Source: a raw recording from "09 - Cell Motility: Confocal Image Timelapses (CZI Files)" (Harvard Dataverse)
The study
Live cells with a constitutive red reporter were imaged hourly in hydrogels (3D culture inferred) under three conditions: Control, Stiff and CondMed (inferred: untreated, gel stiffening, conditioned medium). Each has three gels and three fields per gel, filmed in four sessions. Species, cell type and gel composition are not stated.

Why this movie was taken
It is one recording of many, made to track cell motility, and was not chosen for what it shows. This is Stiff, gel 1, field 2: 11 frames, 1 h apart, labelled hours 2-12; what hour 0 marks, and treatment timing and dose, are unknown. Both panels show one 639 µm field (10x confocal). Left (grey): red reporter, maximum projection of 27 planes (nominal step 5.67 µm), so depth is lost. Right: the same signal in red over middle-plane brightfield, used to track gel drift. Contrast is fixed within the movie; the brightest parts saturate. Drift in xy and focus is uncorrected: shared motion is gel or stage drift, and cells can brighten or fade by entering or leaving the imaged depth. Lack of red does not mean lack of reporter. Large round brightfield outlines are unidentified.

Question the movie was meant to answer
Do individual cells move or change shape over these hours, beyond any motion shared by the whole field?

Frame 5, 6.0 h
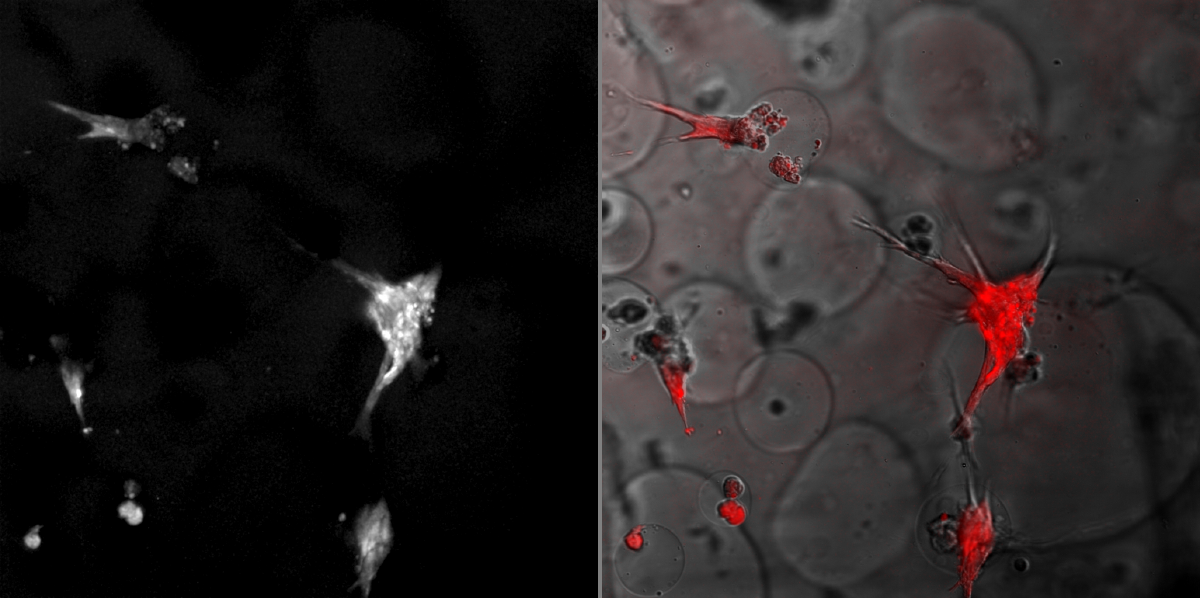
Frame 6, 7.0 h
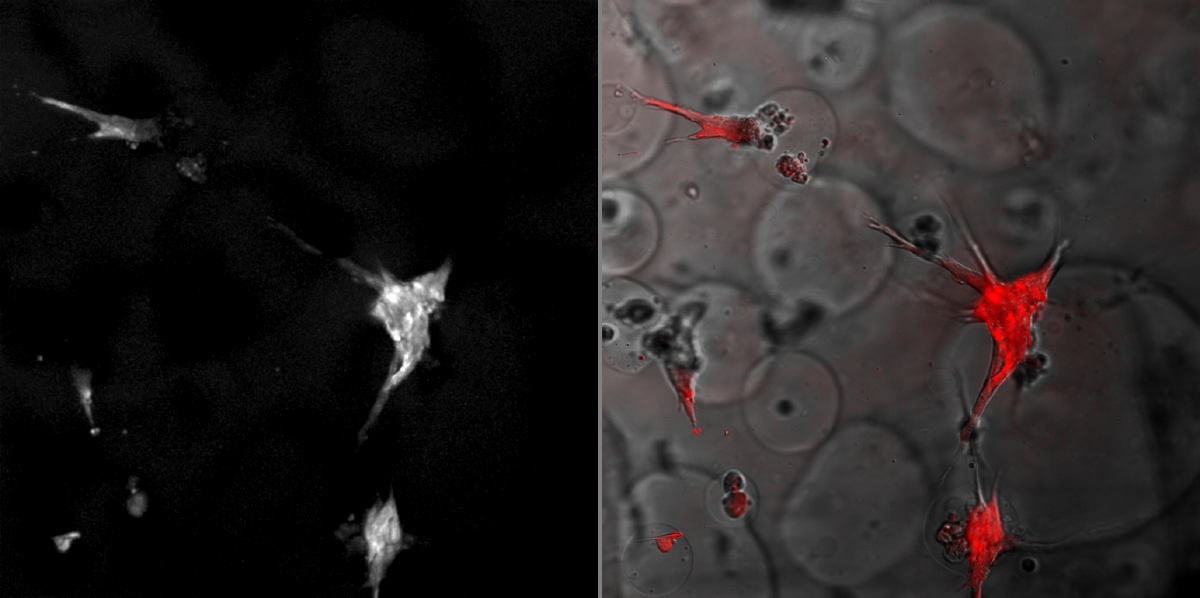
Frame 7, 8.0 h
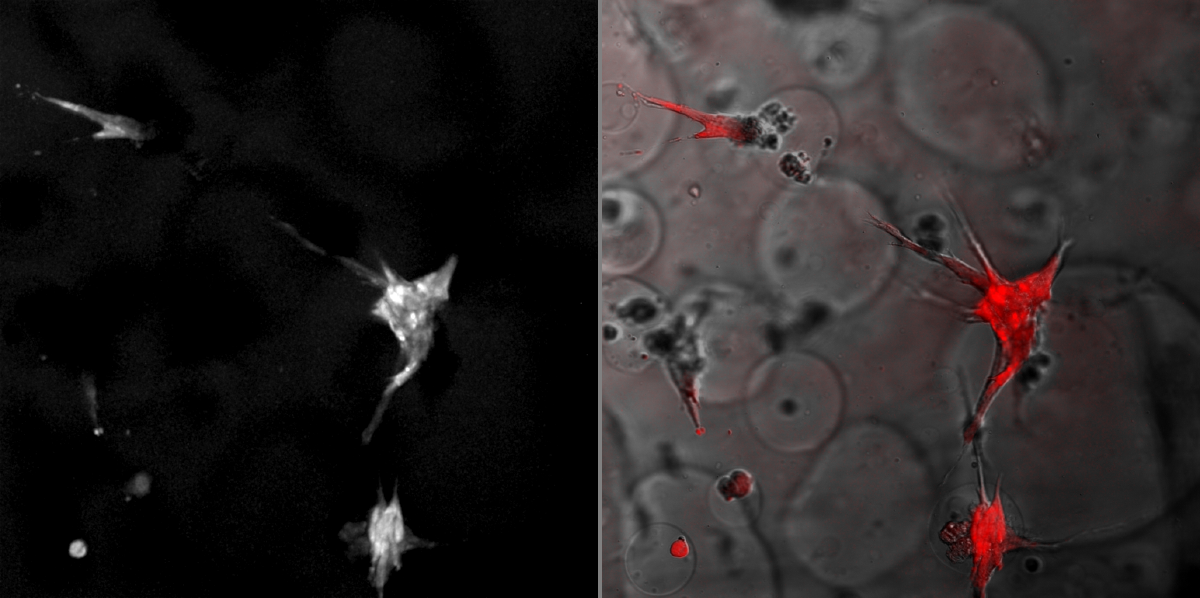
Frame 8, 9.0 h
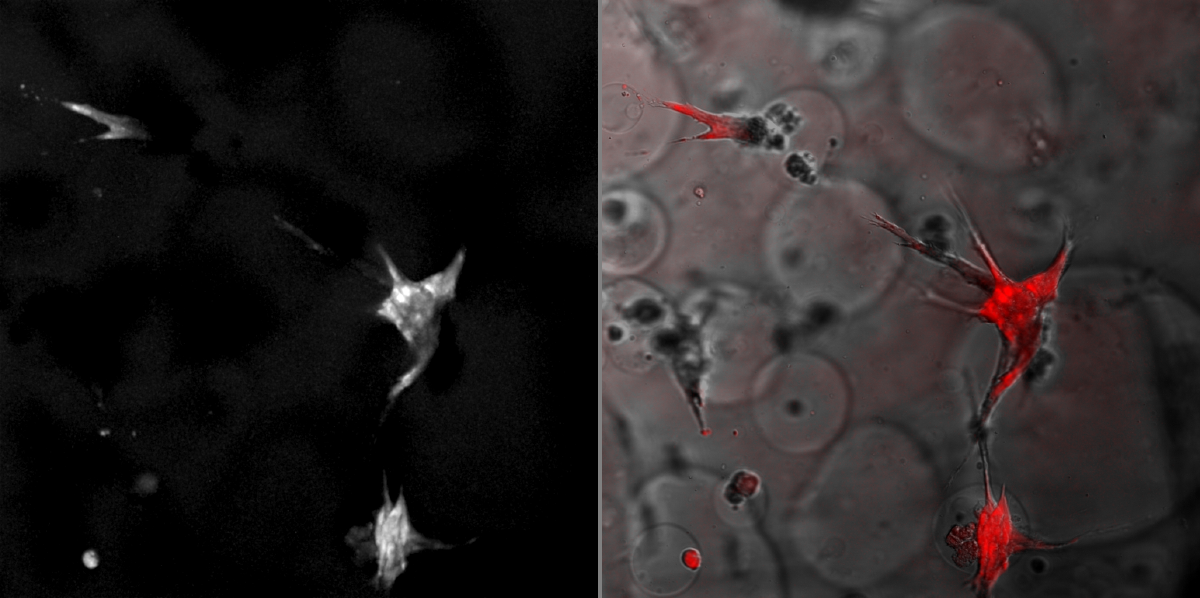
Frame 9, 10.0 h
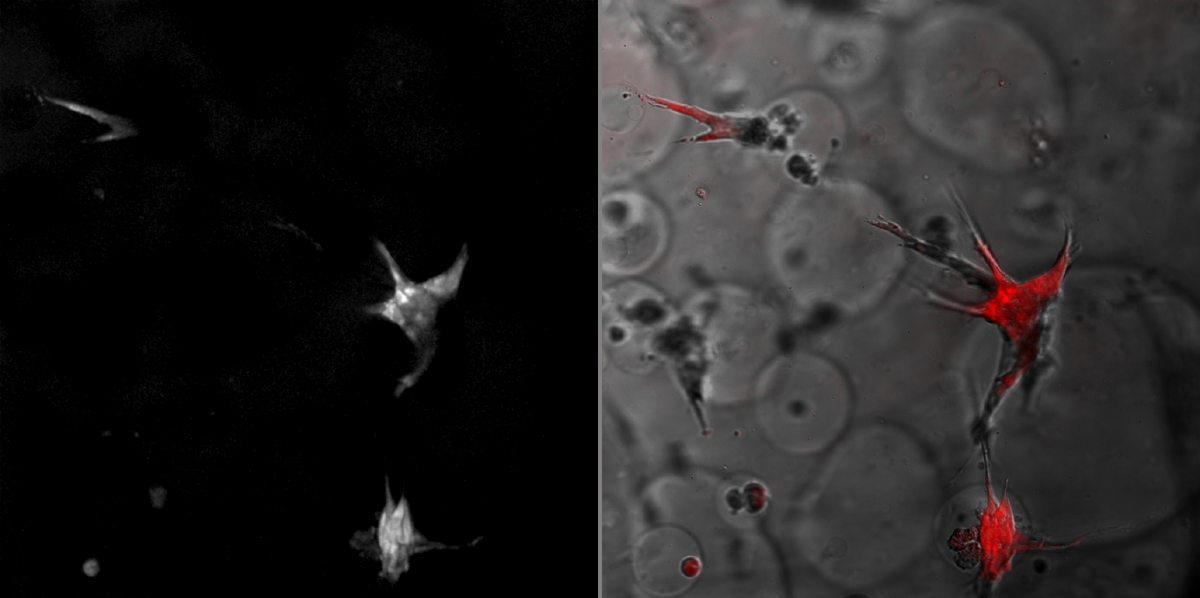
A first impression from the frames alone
The geometry of the focus-drift explanation may not add up. Seen: at 10-12 h these cells lose nearly all reporter, yet their outlines and processes stay recognizable in the single brightfield plane. Background: 27 planes at a nominal 5.67 µm put the stack edges roughly 74 µm from the middle plane. Inference: leaving the stack should need a defocus that erases much of this detail. Either brightfield keeps unusual depth of field, the stack is offset or thinner than nominal, scattering hides the signal, or some cells truly lose reporter. Each reading changes how reporter loss is scored throughout the dataset.

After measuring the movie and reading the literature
Cells fade by drifting out of focus
All seven fully visible red objects in this movie fade almost completely as the gel drifts out of focus, and a rough calibration suggests, without proving it, that the red-imaged layer is thinner than the microscope settings imply; lost reporter is not needed to explain it.

The deciding tests, xz views and z positions from the CZI file, could not be run. What follows rests on projections and one brightfield plane.

Cells in this gel go dark but stay traceable. All 7 red objects clear of the frame edge end at or below 19% of their own peak. The first reader asked whether a nominal stack of about 147 µm fits, since leaving it should mean about 74 µm of defocus and heavy blur. The observation holds.

The fading follows focus. Processes of the large cell start blurred and unlabelled, sharpen and turn red, while other parts blur and go dark; the front slides along continuous processes. The lower-right cell rises from 1% to 100% of its maximum while the left cell falls from 100% to nothing. Of 90 tiles that lose over 80% of red, 81 are blurrier at that point than at their red peak. Nine are not, five of them on the upper-left body; tip movement, shared dimming or local reporter loss could explain these and were not separated.

In five other movies, covering all three conditions, none of 26 non-edge objects fades below 20% of peak. Seven of 26 do fall below 50%, and many peak at frame 8 and lose about a third by frame 11. All six movies dip at 10 h. A shared brightness loss therefore adds to the late darkening here, but it is too small to cause it.

How thick is the red layer? Patches that enter and leave stay above half maximum for about 4 h. Two small red particles cross focus completely; simulated defocus fits both best near 15 µm/h, with 4-25 µm/h also tolerable. This gives about 60 µm, roughly 16-125. A nominal layer needs about 30-37 µm/h, where both fit worse. Candidates seen only partly preferred 20-37 µm/h with poorer fits, which speaks against a very thin layer. Widening the simulation weakened my first estimate of 40 µm. Thinner than nominal is favoured, not shown.

Of the reader's four options, a thinner effective stack is somewhat favoured, with brightfield's extended, non-confocal focus contributing. Large offset, scattering and true reporter loss are not needed. The maximum projection, gamma and display threshold can themselves hide stack limits and shorten the visible window.

The record already warns of focus drift and of variable effective depth, and says that lack of red is not lack of reporter. No source paper was found. Focal drift of tens of micrometres over hours is known. This is an imaging caveat for one movie, not biology.

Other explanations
1) Full 147 µm stack with large brightfield depth of field and faster drift. Transmitted light is non-confocal, and low illumination aperture fits best, so this contributes. As the full answer about 25-30%.
2) Stack offset from the brightfield plane. Median red-sharpness peak lag is 0 h over 117 tiles; the first particle gains red about 1.5-2 h before and loses it about 2-2.5 h after focus. A small offset is possible; as main cause about 5%.
3) Scattering or absorption. Does not predict gain and loss on both sides of focus. About 3%.
4) Reporter loss, death or bleaching. Objects brighten while others fade, and the fade is near-total only in this movie. But most objects in the other movies also fall to about 0.6-0.75 of a peak often at frame 8, so a shared dimming of about 30% at 10-12 h adds here too. As main cause about 3%; in a single object not excluded, least of all in the 9 exception tiles.

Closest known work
PMC4546172 (opened, passages), the nearest: transmitted light on confocals passes no pinhole and has extended focus compared with the fluorescence section; Köhler alignment reduces it. Same: brightfield shows structure that fluorescence misses. Differs: plant cells, no drift, no projected stack.
PMC5943362 (opened, passages): brightfield time-lapse focus control compensating 40 µm of drift over 24 h in yeast. Same: large focal drift over hours, read from brightfield images. Differs: thin chamber, no fluorescence depth test.
PMC11355451 (abstract only): frame alignment for lateral stage drift.
What is left: only a rough, unproven estimate of this movie's effective red depth.

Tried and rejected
First sharpness measure was contaminated by the red overlay; redone on overlay-corrected brightfield. First particle fit had residuals near 40% and one wrong centre; redone on shape, then with a wider range that now includes the nominal-depth speed. That moved the best speed from 10 to 15 µm/h and the depth from about 40 to about 60 µm, with a wider range. Zero-crossing radius is no depth gauge at higher apertures. Partly crossing, duplicate or poorly fitted candidates were not used for the estimate but are reported against it. My first report gave other movies' final red area as 70-83% of peak; the correct range is 68-81%.

